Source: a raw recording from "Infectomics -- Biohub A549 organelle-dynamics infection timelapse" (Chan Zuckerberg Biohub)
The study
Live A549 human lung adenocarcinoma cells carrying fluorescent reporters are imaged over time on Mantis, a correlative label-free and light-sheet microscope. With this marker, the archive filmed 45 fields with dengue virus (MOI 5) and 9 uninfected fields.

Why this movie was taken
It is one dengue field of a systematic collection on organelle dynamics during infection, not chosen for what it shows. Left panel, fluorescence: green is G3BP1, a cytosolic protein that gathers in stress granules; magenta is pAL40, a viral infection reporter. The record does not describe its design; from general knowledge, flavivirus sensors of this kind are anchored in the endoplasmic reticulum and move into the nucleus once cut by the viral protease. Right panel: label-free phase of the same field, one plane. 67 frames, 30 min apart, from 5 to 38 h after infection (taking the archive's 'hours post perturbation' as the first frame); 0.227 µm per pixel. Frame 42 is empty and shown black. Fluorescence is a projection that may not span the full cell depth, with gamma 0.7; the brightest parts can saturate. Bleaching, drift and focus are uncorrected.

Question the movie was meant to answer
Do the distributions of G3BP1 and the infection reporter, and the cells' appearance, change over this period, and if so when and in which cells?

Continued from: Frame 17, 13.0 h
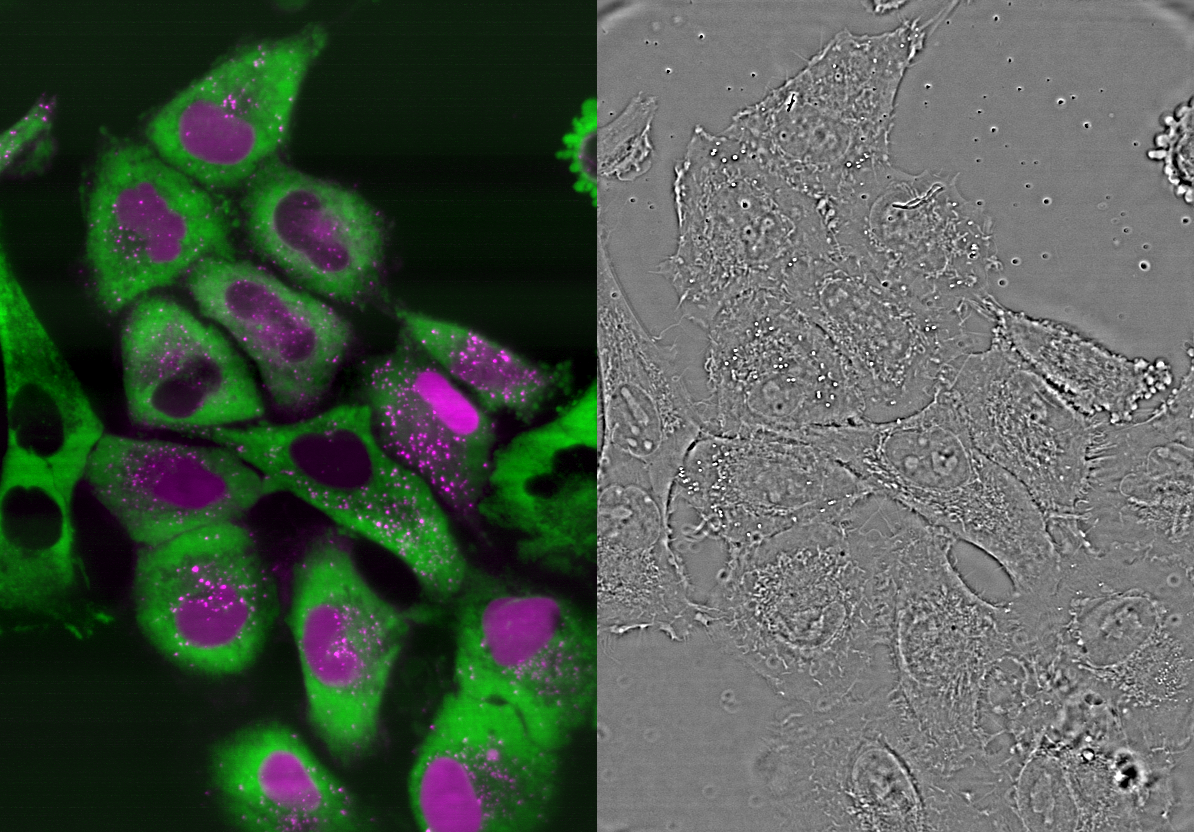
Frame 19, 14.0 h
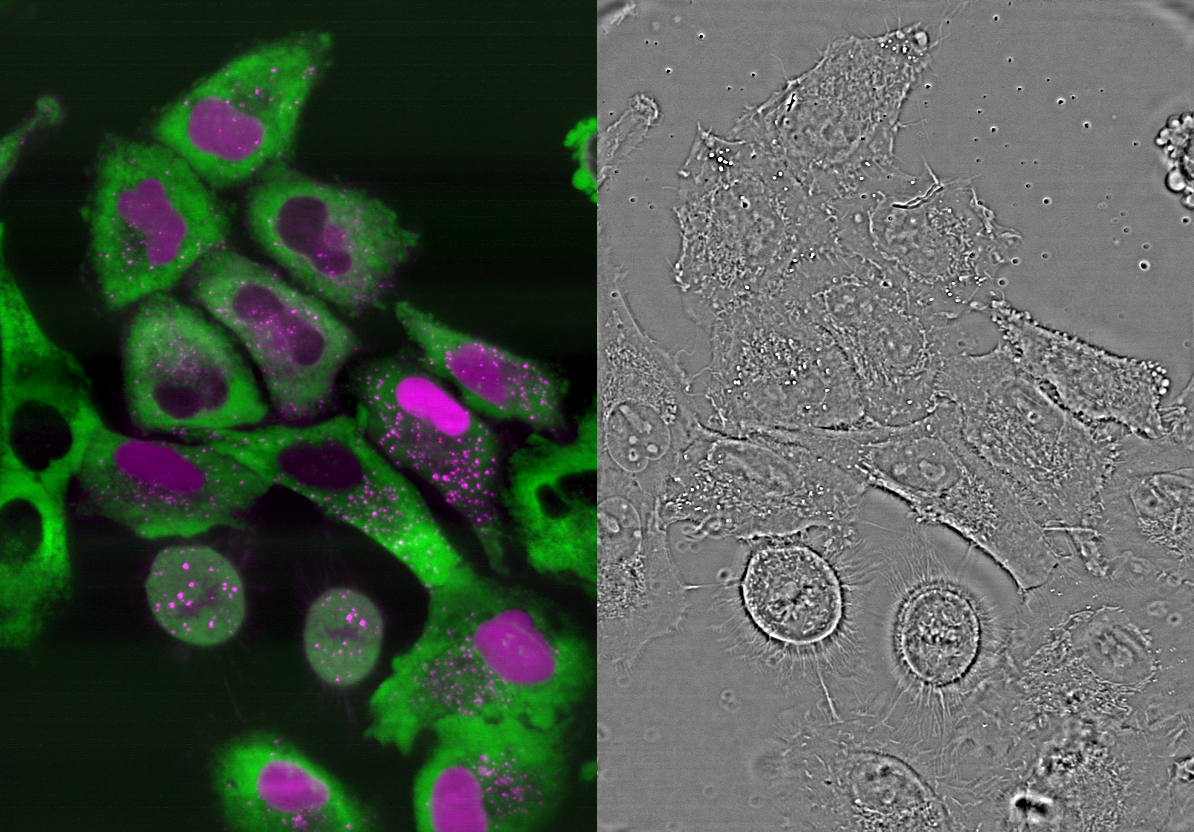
Two neighbouring cells below the gap enter mitosis almost together. In one, pAL40 has already fallen in the nucleus and risen in the cytoplasm by 13.5 h, while G3BP1 still outlines the nucleus, so export or early leakage through nuclear pores probably precedes full envelope breakdown. By 14 h both have rounded on retraction fibres, with G3BP1 and diffuse pAL40 mixed throughout and a central band excluding them, probably chromosomes gathered at a metaphase plate. Their nuclear signal was therefore largely soluble reporter inside the nucleus, not just overlying vesicles. Both nuclei had accumulated it over the preceding hours, so these are probably cells in which protease had already released reporter, and they still divide. pAL40 puncta survive as fewer, larger spots.

The brightest gap daughter keeps its very strong nuclear pAL40, so its gain is sustained. Its sister's nucleus now stands modestly above its cytoplasm; flattening may have unmasked this, so a delayed response is only possible.

A neighbour extends a ruffled lamella into the vacated space. G3BP1 forms no clear granules; the brighter end of the wedge-shaped cell is probably thickening or overlap.

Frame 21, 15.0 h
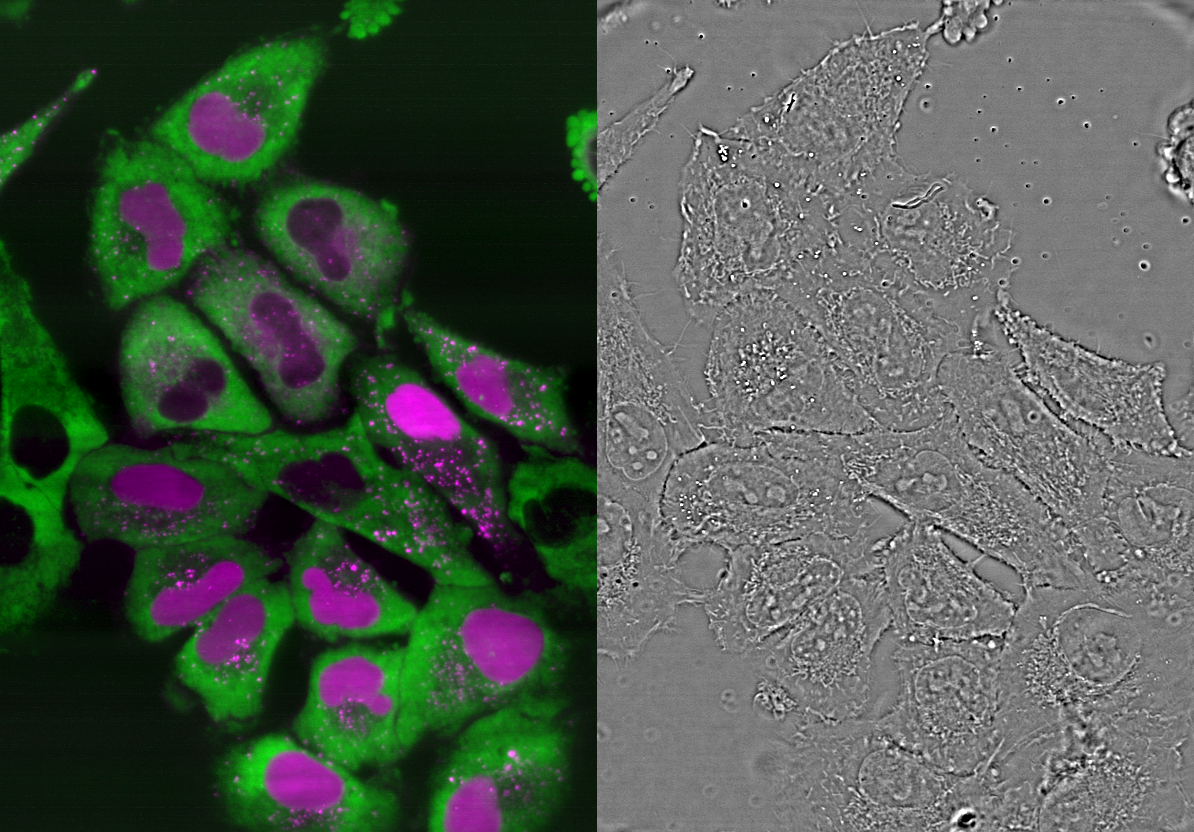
Both mitotic cells below the gap divide, and by 14.5 h four well-attached daughters are already spreading. Each rebuilds a nucleus that excludes G3BP1 and regains pAL40, which stands clearly above the cytoplasm by 15 h, while puncta regroup beside it. Rapid reloading after mixing at mitosis suggests active import or nuclear retention of soluble reporter, rather than simple trapping. This does not show fresh protease cutting, since the mother nuclei already held pAL40. The brightest gap daughter's nucleus is still climbing and is roughly twice as bright as other strong nuclei, so it differs in degree rather than in kind.

In one pair, each nucleus carries a small side lobe. Uneven envelope re-formation or lagging chromosomes could cause this; a viral effect is unproven.

As the daughters fill the space, the neighbouring cell's ruffled edge gives way to a smooth contact, probably contact inhibition of protrusion. The wedge-shaped cell's G3BP1-bright end evens out as it spreads, supporting thickening rather than condensation. Its nucleus stays low in pAL40, and no stress granules form.

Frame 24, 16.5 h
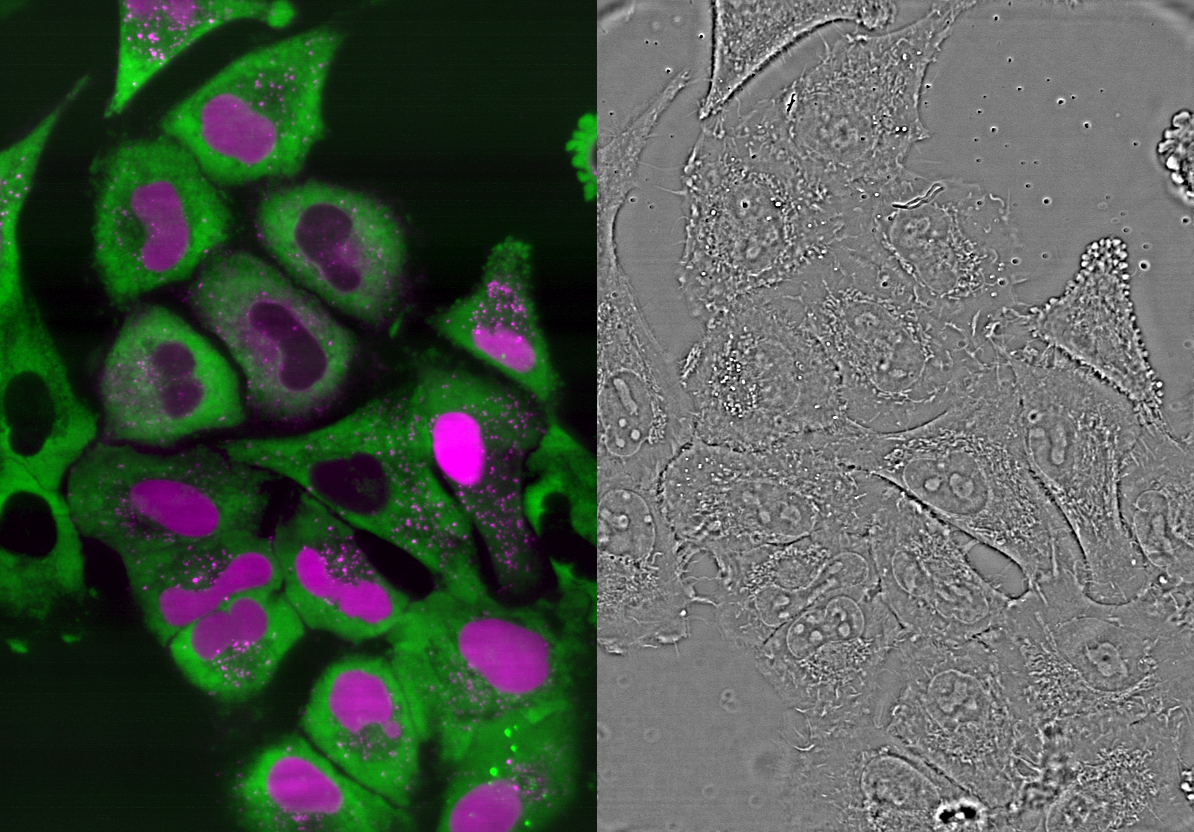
Stress-granule-like foci appear in the lower-right cell that was the first to load its nucleus with pAL40. Several discrete, bright G3BP1 foci arise together by 15.5 h and persist, fewer and coarser, at 16-16.5 h, while most of its G3BP1 stays diffuse. Their scattered, near-simultaneous onset favours granules, some seven hours after its reporter response began; but a cell died next to it, and engulfed G3BP1-bearing debris could look similar. Its neighbours form none.

The brightest gap daughter keeps gaining nuclear pAL40, reaching the limit of what the display can show, while it reorients and spreads a broad front. Its nucleus becomes indented at 16 h, then a smooth, upright oval, so the cytoskeleton is probably turning and squeezing it without collapse. Its puncta scatter and look finer. Its sister pivots into a compact wedge behind a blebbing front; its nucleus is now much brighter, consistent with a delayed response, although compaction may add to it.

Below the gap, several daughters' nuclei lengthen or bend, some around clustered puncta. Pressure from the centrosome-Golgi region could explain this, making lagging chromosomes less necessary as an explanation for the earlier lobes. The wedge-shaped cell's nucleus stays low in pAL40, as does its whole cytoplasm.

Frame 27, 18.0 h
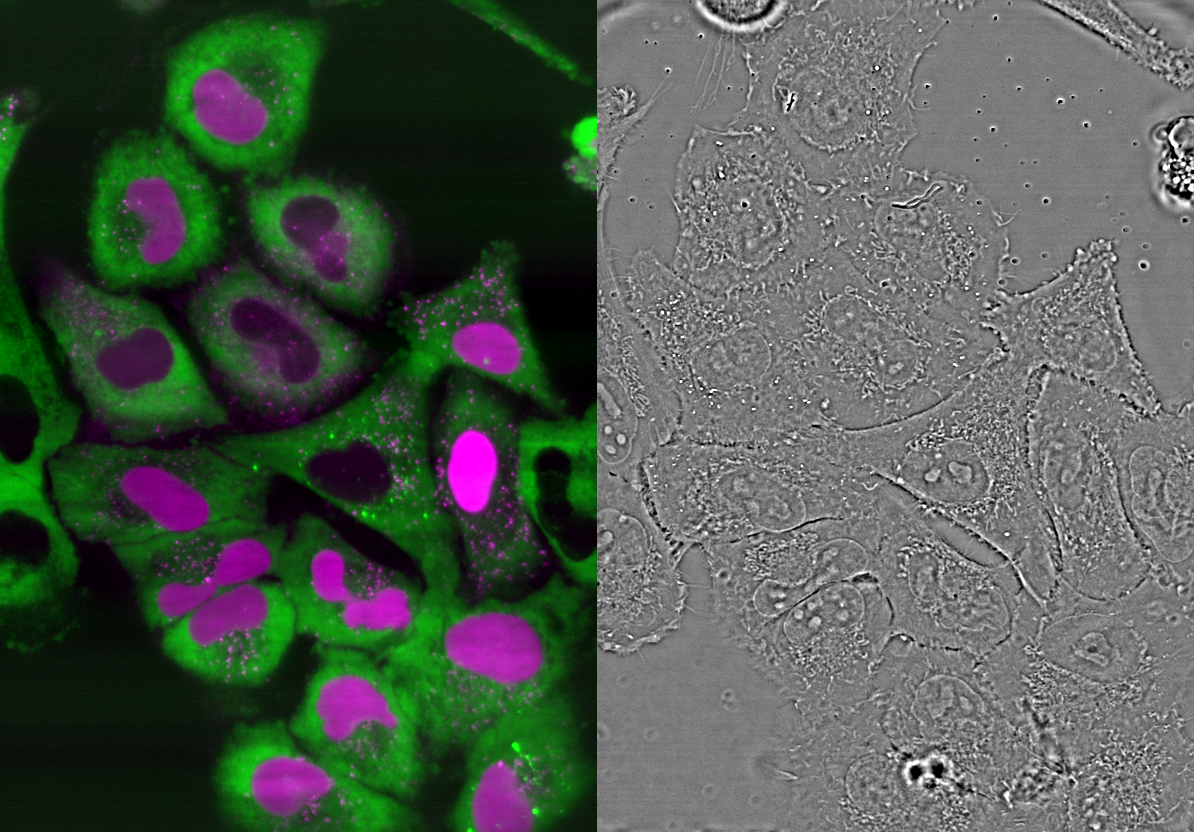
The wedge-shaped cell now mounts its own stress-granule response. Its G3BP1 was diffuse at 16.5 h; fine foci appear by 17 h, are most obvious around the nucleus and along the gap-facing side at 17.5 h, and are somewhat fewer at 18 h. They are mostly distinct from its pAL40 puncta, which fits mRNA condensates rather than reporter vesicles. Viral RNA activating PKR is possible. Its low nuclear pAL40 does not argue against infection, because this cell makes little diffuse reporter: the nucleus is dim, yet about twice as bright as the surrounding cytoplasm.

The two readouts are not tied together. The brightest gap daughter has intense nuclear pAL40 and diffuse G3BP1, whereas the lower-right cell combines strong nuclear reporter with discrete foci. Those foci keep moving and changing in number, and finer ones accompany the coarse ones, which favours granules over engulfed debris without excluding it.

The gap daughter's sister flattens, and its broader nucleus still stands far above its cytoplasm, so a delayed response, not compaction, is the better explanation for its pAL40. Below the gap, one daughter's nucleus pinches into lobes around clustered puncta, with no loss of its reporter.

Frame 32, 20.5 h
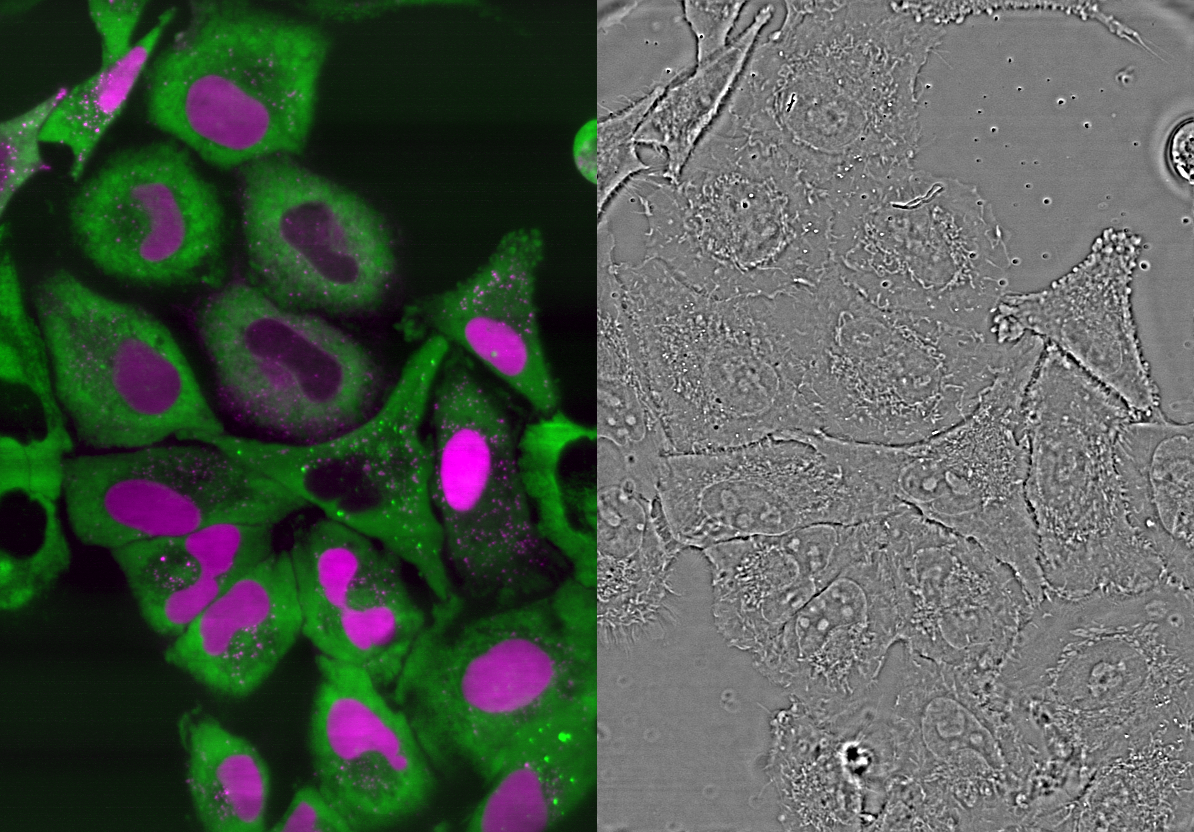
The wedge-shaped cell's stress granules are dynamic: most of its G3BP1 foci fade by 19-19.5 h, then discrete foci reappear, clearest across its cytoplasm at 20.5 h. In hepatitis C infection, cells alternate between PKR-driven translational arrest and GADD34-driven eIF2α dephosphorylation (PMC4996823). Such cycling is possible here, but one recurrence is not proof. The foci in the lower-right cell stay mobile but last throughout, so they behave differently.

A new cell joins the reporter response late. At the left of the upper sheet, a cell whose nucleus matched its cytoplasm at 16.5 h now holds several times more pAL40 in the nucleus, without dividing, so release of reporter is still being triggered cell by cell.

Division continues. The cell at the lower edge rounds at 19.5 h, with pAL40 mixed through the cytoplasm, shows retraction fibres at 20 h, and gives two daughters by 20.5 h whose nuclei already concentrate pAL40, again favouring rapid import of soluble reporter. At the upper edge, a cell rounded at 18 h is replaced by 19 h by two elongated cells joined by a thread, probably daughters, and the nucleus in view is already intensely loaded.

The brightest gap daughter keeps its nuclear signal and granule-free G3BP1. The cells around the slit spread and close most of it.

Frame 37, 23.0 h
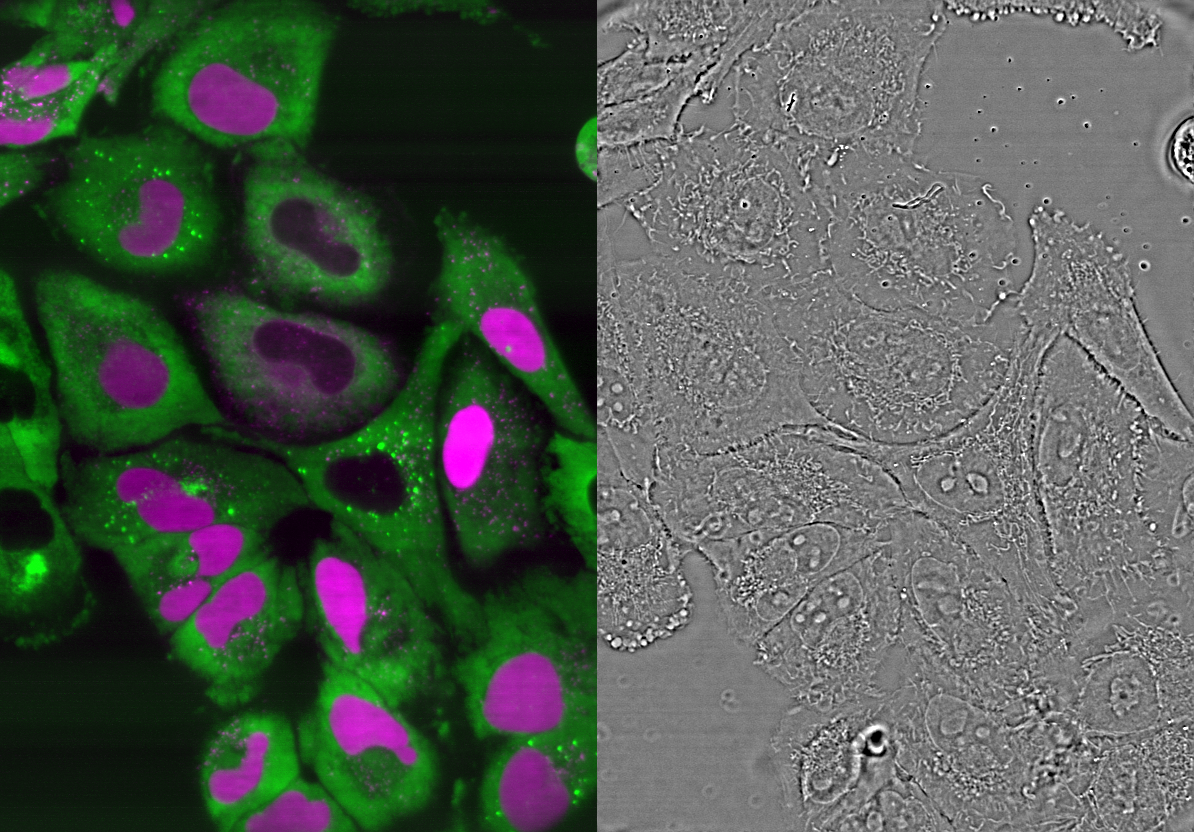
Stress-granule assembly is no longer confined to isolated cells. In the wedge-shaped cell, G3BP1 foci multiply and coarsen beside the nucleus by 22-23 h, probably as condensates grow and fuse during a longer translational arrest; this episode has not dissolved as the last one did. Its left-hand neighbour forms scattered foci at 22 h that partly gather into a patch against its nucleus by 22.5-23 h. A lower-left cell develops a large irregular G3BP1 cluster by 22.5 h, and a cell in the upper sheet forms many foci between 22.5 and 23 h. Staggered onset, with diffuse G3BP1 in adjacent cells, favours cell-by-cell triggers such as viral RNA activating PKR over a culture-wide shock, though this remains inferred.

The neighbour and upper-sheet cell already held nuclear pAL40, so reporter localisation and granules can coexist; neither nucleus gains reporter as granules form. The brightest gap daughter stays granule-free. Below the gap, one dumbbell nucleus straightens by 21.5 h without losing reporter, so its pinching was reversible deformation.

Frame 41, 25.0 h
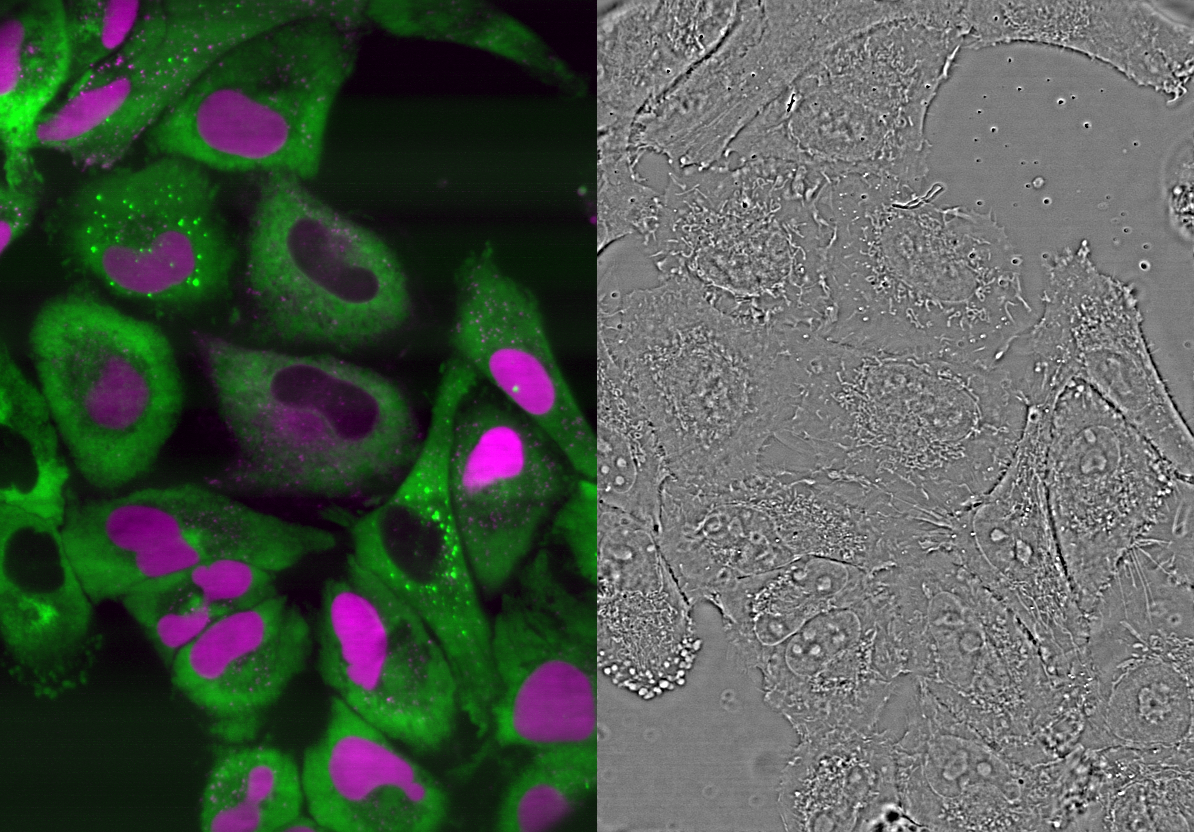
The stress granules now follow different courses in different cells, so translational arrest appears to be released in some while persisting in others. The wedge-shaped cell's left-hand neighbour consolidates its scattered G3BP1 into a compact patch by 24-24.5 h, then loses nearly all of it by 25 h without losing nuclear pAL40. The lower-left cell's cluster also thins to a faint patch. A cell at the right edge shows a burst of foci at 24 h that has largely gone an hour later, though only part of it is in view. The upper-sheet cell instead keeps prominent foci around its nucleus. Reversal fits renewed eIF2α dephosphorylation, but that is inferred.

The wedge-shaped cell retains its granules as it contracts into a column, leaving retraction fibres; the foci crowd beside its nucleus, which remains low in pAL40, so packing probably contributes to their density.

The brightest gap daughter narrows and its nucleus shortens. Its lower nuclear border blurs by 25 h as puncta gather there; overlap or tilting is likelier than established leakage.

